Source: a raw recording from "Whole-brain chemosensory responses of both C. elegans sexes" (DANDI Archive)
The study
The authors record calcium activity across the nervous system of adult C. elegans hermaphrodites and males while food, pheromone, odour, salt, osmotic and toxic cues flow past the nose in random order, each for 15 s followed by 45 s of buffer, to compare chemosensory responses between the sexes.

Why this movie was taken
It is one recording of many in that collection, not chosen for what it shows, and may be uneventful. One adult male (20220329_m6; NeuroPAL strain with GCaMP6s in all neuronal nuclei) is held folded in a U-shaped microfluidic trap. Left panel: whole field, head on the left (nose up), tail on the right, mid-body out of view; green is GCaMP6s (brighter means more calcium), magenta a calcium-insensitive red marker of neuronal nuclei. Right panel: the same head enlarged 2x, GCaMP6s alone in gray. 100 mM NaCl (low salt) flows from 15.4 to 30.1 s, its first presentation in the recording; buffer before and after. The clip is 160 frames, 0 to 59.77 s, about 0.38 s apart; left-panel pixels are 0.4 µm. Each frame is a maximum projection of 23 smoothed spinning-disk planes, so nuclei at different depths can overlap. Contrast is fixed; motion and bleaching are uncorrected. Specks along the body can be gut autofluorescence. The picture may be rotated or mirrored.

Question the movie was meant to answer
Does GCaMP6s signal in head or tail neurons change around the low-salt delivery or its return to buffer, and if so where and when?

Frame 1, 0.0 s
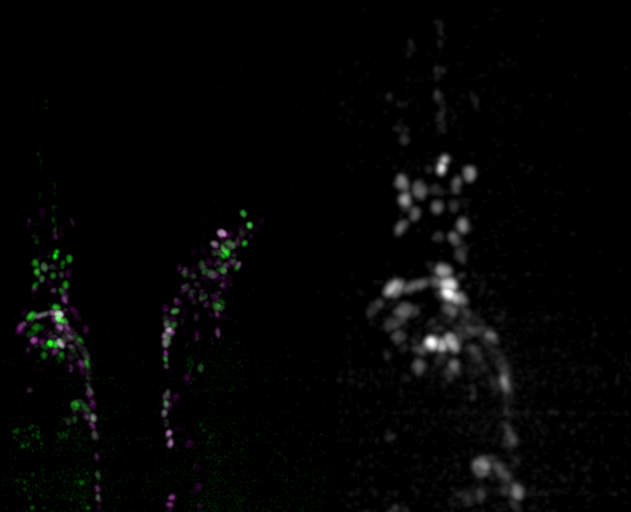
The animal's nervous system is a small, fixed set of neurons, 302 in hermaphrodites and more in males, whose extra cells lie mostly in the tail and serve mating. Here the head ganglia surround the pharynx and feed the ventral cord, seen as a chain of nuclei running backward, while a dense crowd of nuclei fills the tail ganglia.

Amphid neurons reach the nose with sensory cilia and keep their cell bodies farther back, so a salt response should appear among head nuclei well behind the nose. In other work, mainly in hermaphrodites, the paired ASE neurons divide the task: ASEL is excited by rises in NaCl and ASER by falls. Interneurons then pass the signal toward motor circuits. The 100 mM step therefore tests both onset and removal; tail activity would have to be relayed or spontaneous, since the cue flows past the nose.

The male is now in buffer, 15 s before salt. GCaMP6s is uneven: a close pair of nuclei in the anterior head group, several behind it, a tight row farther back and a few near the tail tip are brightest. One frame cannot separate high resting calcium from strong expression or overlapping nuclei, so this pattern is the baseline, and I assign no cell identities.

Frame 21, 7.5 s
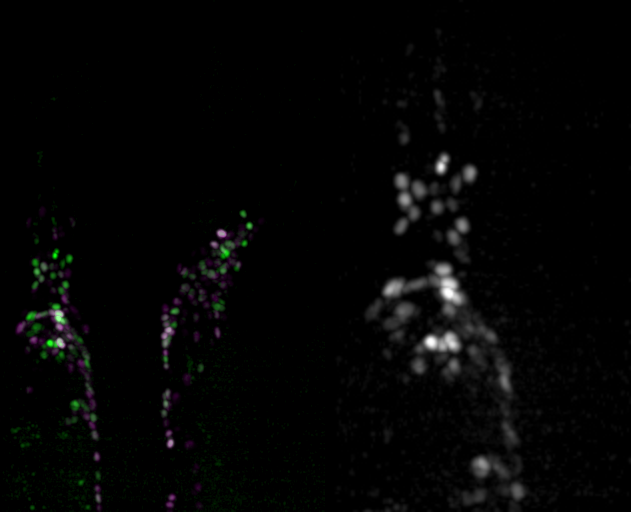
The male's nervous system is calm but not frozen in buffer: no neuron shows an abrupt calcium event, while a few drift slowly in opposite directions. The anterior pair, the front cluster's brightest nucleus, the row's brightest nucleus and the bright tail-tip nuclei hold their level. The row's nucleus nearest the cord, however, gains about 15% in GCaMP6s by 7.5 s, while faint nuclei on the side opposite the cord dim slightly. In the cord leading to the tail, one nucleus loses about a third of its GCaMP6s as its neighbour gains about a fifth.

Bleaching should dim all nuclei alike, so opposite changes in neighbours suggest slow shifts of activity, probably the end of something that began before the clip. The marker drifts the same way in these nuclei, which would suggest movement, but their positions barely change, so I cannot yet say which.

The head is still to within a fraction of a micrometre. With salt about 8 s away, a sudden change should stand out, but a slow one would have to be separated from this drift.

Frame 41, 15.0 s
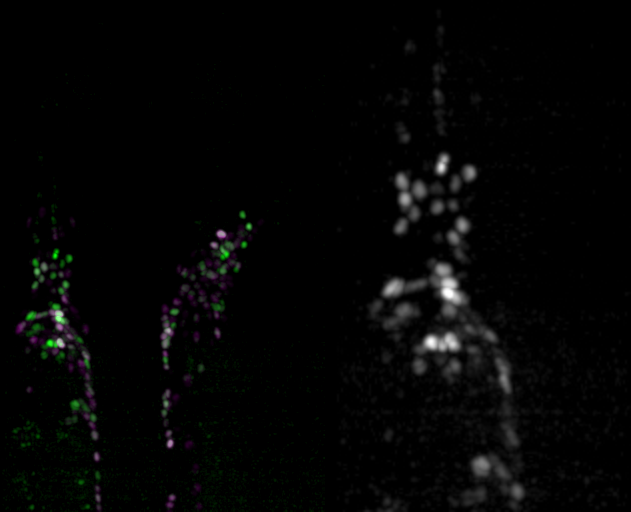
The male reaches the end of the buffer period with slow drift but no abrupt event, and salt is due 0.4 s after this frame. The anterior pair, the row's brightest nucleus and the front cluster's brightest nucleus hold their level. The row's nucleus nearest the cord has passed its peak and lost about a tenth of its GCaMP6s since 7.5 s, and the brightest nucleus's neighbour in the front cluster has begun a similar, smaller decline. At the start of the cord, a nucleus brightens by about 40% between 10 and 15 s. The tail tip shifts by about 0.5 µm near 11 s and largely returns, so small tail changes around then are mechanical.

Fifteen seconds is long compared with GCaMP6s decay, so the steady nuclei carry a tonic signal or simply much indicator. In other recordings, restrained worms show slow, antagonistic activity in command and motor neurons that is only weakly tied to stimulus onset [PMC13661047]. The drifts here could be such activity. A change that merely continues one of them after 15.4 s should therefore not be credited to salt.

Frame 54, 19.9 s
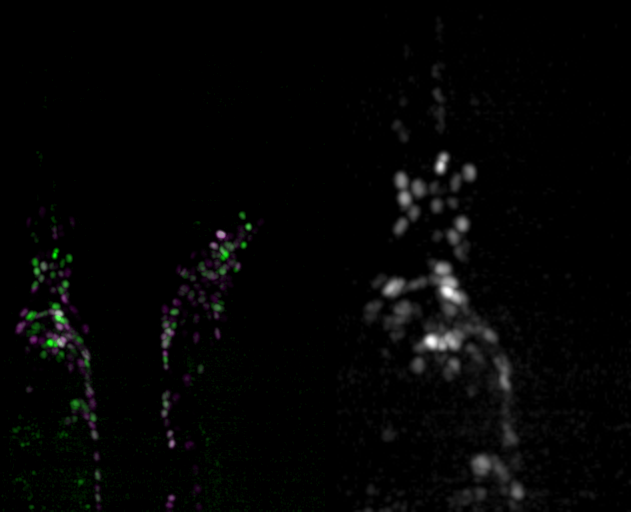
Within 4.5 s of salt the male's head circuit begins to change in two opposing groups. The brightest nucleus's neighbour in the front cluster loses about 20% of its GCaMP6s since 15.0 s, and the row's nucleus nearest the cord loses about 25%. Meanwhile nuclei beside the row rise from about 17–18 s: one toward the cord gains about 40%, and a fainter one on the row's nose side roughly doubles. A nucleus at the head's edge opposite the cord also appears from darkness between 18.4 and 19.9 s, about 3 s after delivery. In the cord near the tail, one nucleus loses about a quarter of its GCaMP6s, so the change reaches motor territory.

The edge nucleus has the timing of a salt response; ASEL is excited by NaCl rises [PMC8429449], but I cannot identify the cell. The fading pair was already drifting down before salt, so its decline may be spontaneous.

The marker changes in the same nuclei, even more strongly, although they stay within about 0.3 µm. Adjacent nuclei changing oppositely in place do not look like tissue movement; more likely this marker signal is not truly calcium-insensitive. The anterior pair and the row's brightest nucleus do not change.

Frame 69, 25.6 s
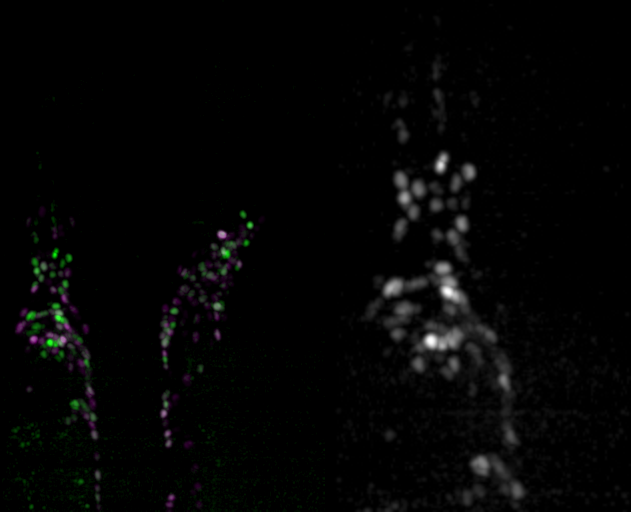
The male's neurons complete a coordinated switch during salt. Since 19.9 s the fading group has kept falling: the front-cluster nucleus is about 40% below its pre-salt GCaMP6s, as is the row's nucleus nearest the cord. The rising group has climbed: the nucleus beside the row toward the cord peaks near 22 s, a nucleus opposite the cord more than doubles, and two faint nuclei at the rear of the anterior group begin a slower rise.

The cord near the tail switches too. One nucleus loses about two thirds of its GCaMP6s between 20 and 25.6 s, while two neighbours nearer the tail brighten. Each stays in place, so the bright spot changes cell rather than position. Opposed changes in head and cord fit an exchange between command states, such as the antagonistic AVA and RME activity known from other work [PMC13661047]; the identities here are a guess.

The edge nucleus behaves differently: it peaks at about 21–22 s and falls by roughly 40% while salt continues. An adapting sensory response would do this, although its onset coincides with the wider switch. The tail tip shifts by about 0.5 µm near 22–26 s, too little to explain these changes.

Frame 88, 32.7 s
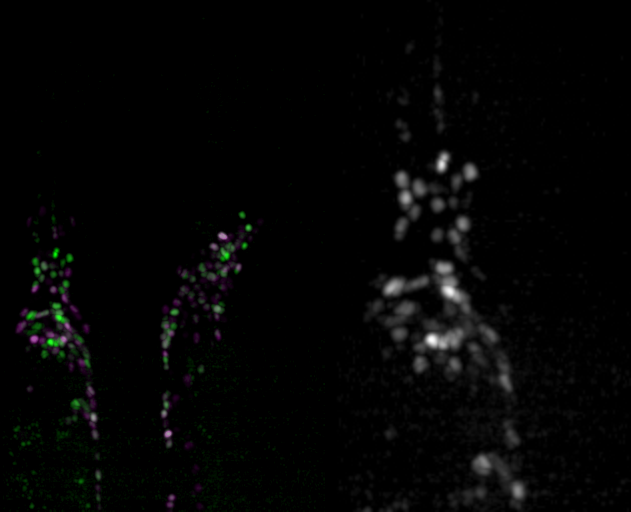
The male's neurons hold the switched state through the end of salt, and one more head nucleus brightens at removal. The fading front-cluster nucleus and the row's nucleus nearest the cord stay dim, while the opposing nuclei remain bright. In the cord near the tail, a nucleus beside the one that had dimmed nearly doubles its GCaMP6s between 26 and 29 s and then holds. A tail-ganglion nucleus is also brighter than before salt. Activity far from the nose has therefore changed, although it need not have been relayed from salt sensors.

The removal candidate lies in the faint bridge between two front-cluster nuclei. Its GCaMP6s rises by about 40%, from a low near 29 s to a plateau by 32 s, and its marker roughly doubles. This starts within about a second of the recorded switch at 30.1 s, possibly just before it, so the timing fits removal without proving it. ASER is excited by falling NaCl, but in one study wild-type ASER did not respond after only 30 s in 100 mM [PMC8429449], so I do not assign it.

The anterior pair and the row's brightest nucleus barely change.

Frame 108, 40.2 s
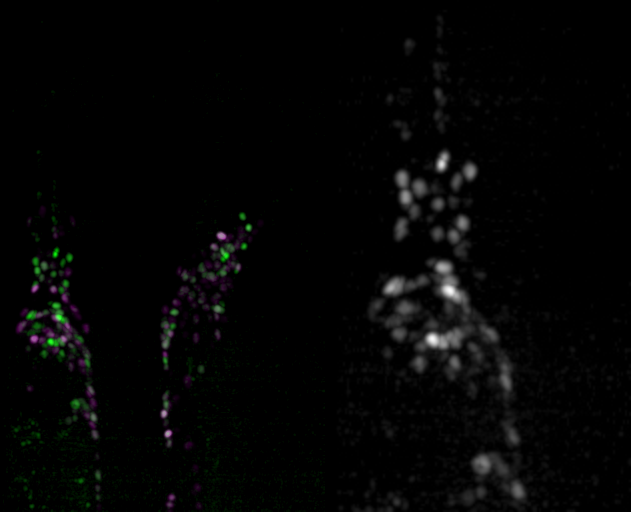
The male's removal candidate turns out to be transient, while the wider switched state persists in buffer. The nucleus in the bridge between two front-cluster nuclei falls from its peak near 32.5 s almost to its pre-removal GCaMP6s by 40.2 s, and its marker declines with it. A rise at the switch followed by decay over about 8 s is what a response to salt removal could look like, although one trial cannot exclude coincidence.

The other changes do not follow the cue back. The fading front-cluster nucleus stays at about half its pre-salt level, the row's nucleus nearest the cord dims a little further, and the two nuclei at the rear of the anterior group keep climbing. In the cord near the tail, one nucleus stays dim, its neighbour stays bright and a third brightens further. Activity that outlasts salt by 10 s is more like a maintained command state than a sensory signal.

The nucleus at the head's edge opposite the cord, which brightened early in salt, keeps fading apart from a small rise near 32 s. The anterior pair changes little.

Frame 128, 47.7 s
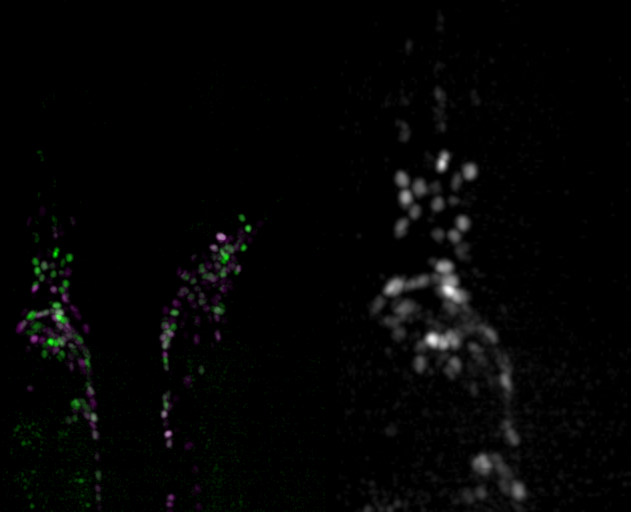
The male's switched state begins to reverse well after salt removal. The opposing group gives way first: from about 43 s the nucleus beside the row toward the cord, the one on the row's nose side and the one opposite the cord all lose GCaMP6s, by about 40–50% at 47.7 s. The two nuclei at the rear of the anterior group stay high until about 46 s and then start down. The front-cluster nucleus that had faded starts to brighten only at about 47.4 s.

The nucleus in the bridge between two front-cluster nuclei rises again, by about 40% between 44.5 and 46.5 s. No cue changes then, so this cell can brighten without salt removal, which weakens the case that its rise near 30 s was a sensory response. It could instead be an interneuron that takes part in both events.

The reversal begins about 13 s after salt ended, too late for a prompt ASE response, and is probably spontaneous. The nuclei keep their positions to within a fraction of a micrometre while neighbours change in opposite directions, so movement and bleaching are poor explanations.

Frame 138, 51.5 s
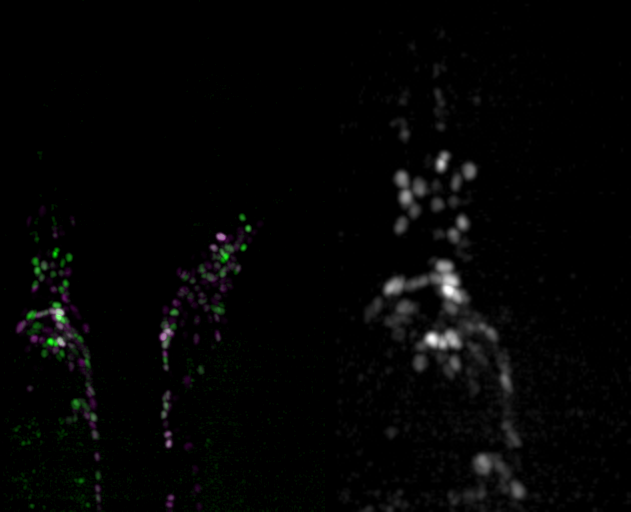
The male's neurons switch back quickly: this is the clearest calcium-like event of the recording. The front-cluster nucleus that had faded rises from about 5.8 to 8.7 units of GCaMP6s between 47.7 and 51.5 s, most of it by 50 s, and now nearly matches its level before salt. The row's nucleus nearest the cord gains about 60–70%, and the nucleus just behind the front cluster starts to recover. The two nuclei at the rear of the anterior group lose about a third.

The cord near the tail reverses in step. A nucleus at its tail end recovers almost to its opening level by about 50 s, another starts to brighten, and the neighbour that had been bright dims. Head and cord thus change together within a few seconds.

A fast rise after a slow decline, with an opposing group falling, fits a command neuron group turning on again; AVA-like cells and reversal motor neurons are a plausible guess. It comes about 18 s after salt removal with no cue change, so it is probably spontaneous. The marker follows in the same nuclei without displacement, so overlap from movement is unlikely. The anterior pair holds nearly steady.

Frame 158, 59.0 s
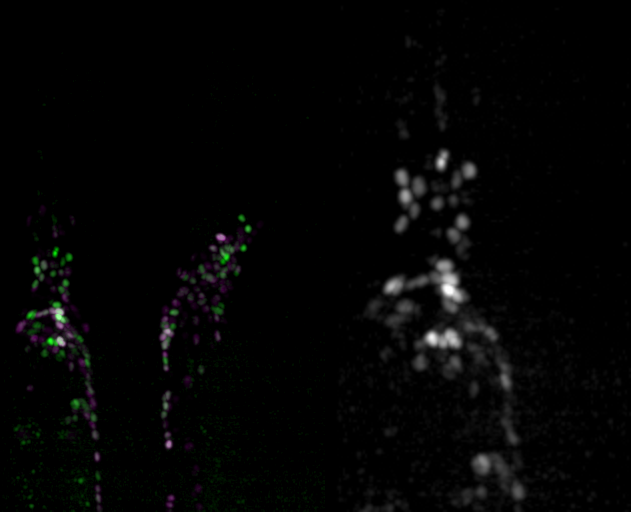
The male's neurons finish returning to a pattern close to that before salt. The row's nucleus nearest the cord continues to rise until about 55 s and then holds near its early level, the nucleus just behind the front cluster recovers fully, and the front-cluster nucleus stays at about 90% of its opening GCaMP6s. Their opponents fall to baseline: the nuclei opposite the cord, beside the row and at the rear of the anterior group are about as faint as just before salt. In the cord near the tail, one nucleus has recovered only about half its pre-salt level, while its formerly bright neighbour has dimmed almost to its starting level.

The anterior pair and the row's brightest nucleus have lost about a tenth since the start, smoothly and without an event, as bleaching would cause.

The whole excursion therefore began around salt delivery and ended long after removal. Because some fading was under way before 15.4 s and the return had no cue, salt may have influenced the switch but need not have caused it. Repeated trials in identified, tracked neurons would be needed to decide.

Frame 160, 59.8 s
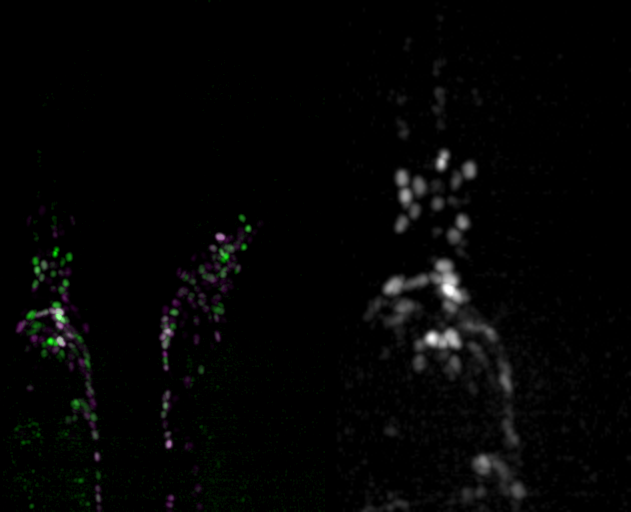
The male's neurons do not visibly change their calcium activity in these last 0.8 s, more than 29 s after salt removal. The anterior pair, the front cluster, the bright row and the tail-tip nuclei all keep their level, in the pattern close to that before salt.

A weak spot behind the row, seen at 59.0 s, has almost gone by 59.4 s. GCaMP6s in a nucleus usually takes a second or more to decay, so this was noise rather than a signal. The nucleus in the bridge between two front-cluster nuclei may be brightening slightly, but the change in GCaMP6s is within frame-to-frame scatter.

The answer is unchanged: a coordinated excursion in head and cord neurons began around salt delivery and reversed long after removal, with one head nucleus brightening early in salt and another near removal. None can be tied to salt with certainty from a single trial.

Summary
The male's head ganglia surround the pharynx and feed the ventral cord, and a dense tail ganglion holds many male-specific mating neurons. In other work ASEL is excited by NaCl rises and ASER by falls, and interneurons pass the signal toward motor circuits.

In buffer (0–15 s) most bright nuclei were steady, but a few head and cord nuclei drifted slowly. During salt (15.4–30.1 s) two groups changed in opposite directions. A front-cluster nucleus and the row's nucleus nearest the cord lost about 40–50% of their GCaMP6s, while nuclei beside the row, opposite the cord and at the rear of the anterior group rose from about 17–18 s. Cord nuclei near the tail switched too. A nucleus at the head's edge appeared at 18–20 s, peaked near 21–22 s and faded. Another, in the front-cluster bridge, rose near 30 s, decayed by 40 s and rose again at 44.5–46.5 s without a cue. The opposing group fell from about 43 s, and the faded nuclei recovered rapidly at 47.5–50 s, restoring a pattern close to that before salt. The anterior pair and the row's brightest nucleus changed only by about 10%, smoothly.

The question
Yes, GCaMP6s signal changes in head and cord neurons around the low-salt delivery, and in at least one tail-ganglion nucleus, but the cause is not settled. Compare 15.0 with 19.9 and 25.6 s for the onset, 28.9 with 32.3 s for the bridge nucleus, and 45.9 with 51.5 s for the return. The edge nucleus, rising about 3 s after delivery and fading during salt, is the best candidate for a salt response; it could be ASEL, but it is unidentified. The bridge nucleus is a weaker candidate for removal. The wider switch looks more like a change of command state: some fading preceded salt, and the return came about 17 s after removal with no cue. The brightest nuclei reach the display limit, so rises there could be missed.

One caution applies throughout. The supposedly calcium-insensitive marker changes in the same nuclei, usually more strongly. Yet the nuclei stay within about 0.3 µm, neighbours change oppositely, and their time courses differ, so movement is a poor explanation. In another recording of this collection, with strong odour, the same channel steps at cue onset together with GCaMP6s. The two signals may be mixed or their labels exchanged, so a marker-corrected ratio would be misleading here.

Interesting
1. Head and cord nuclei near the tail switch together and then back, with a slow decline and a fast recovery. This could be AVA-like reversal neurons and forward-active opponents with their motor neurons; antagonistic AVA and RME activity is known from other work [PMC13661047]. I am confident of the event, unsure of the identities. Test: identify these nuclei by NeuroPAL colours and compare many salt and buffer-only trials.

2. No clear, specific ASER-like response follows removal. This may be expected: in one study wild-type ASER did not respond to removal after 30 s in 100 mM NaCl but did after longer exposure [PMC8429449]. Test: lengthen the salt pulse and ask whether the bridge nucleus or another cell responds more strongly.

3. The male drifts slightly: over the minute, tail-tip nuclei move about 1.5 µm toward the body and the anterior pair about 1 µm toward the nose. Weak muscle activity or passive slippage could do this. I am fairly sure of the drift, not its cause. Test: track the whole body, with and without paralysis.

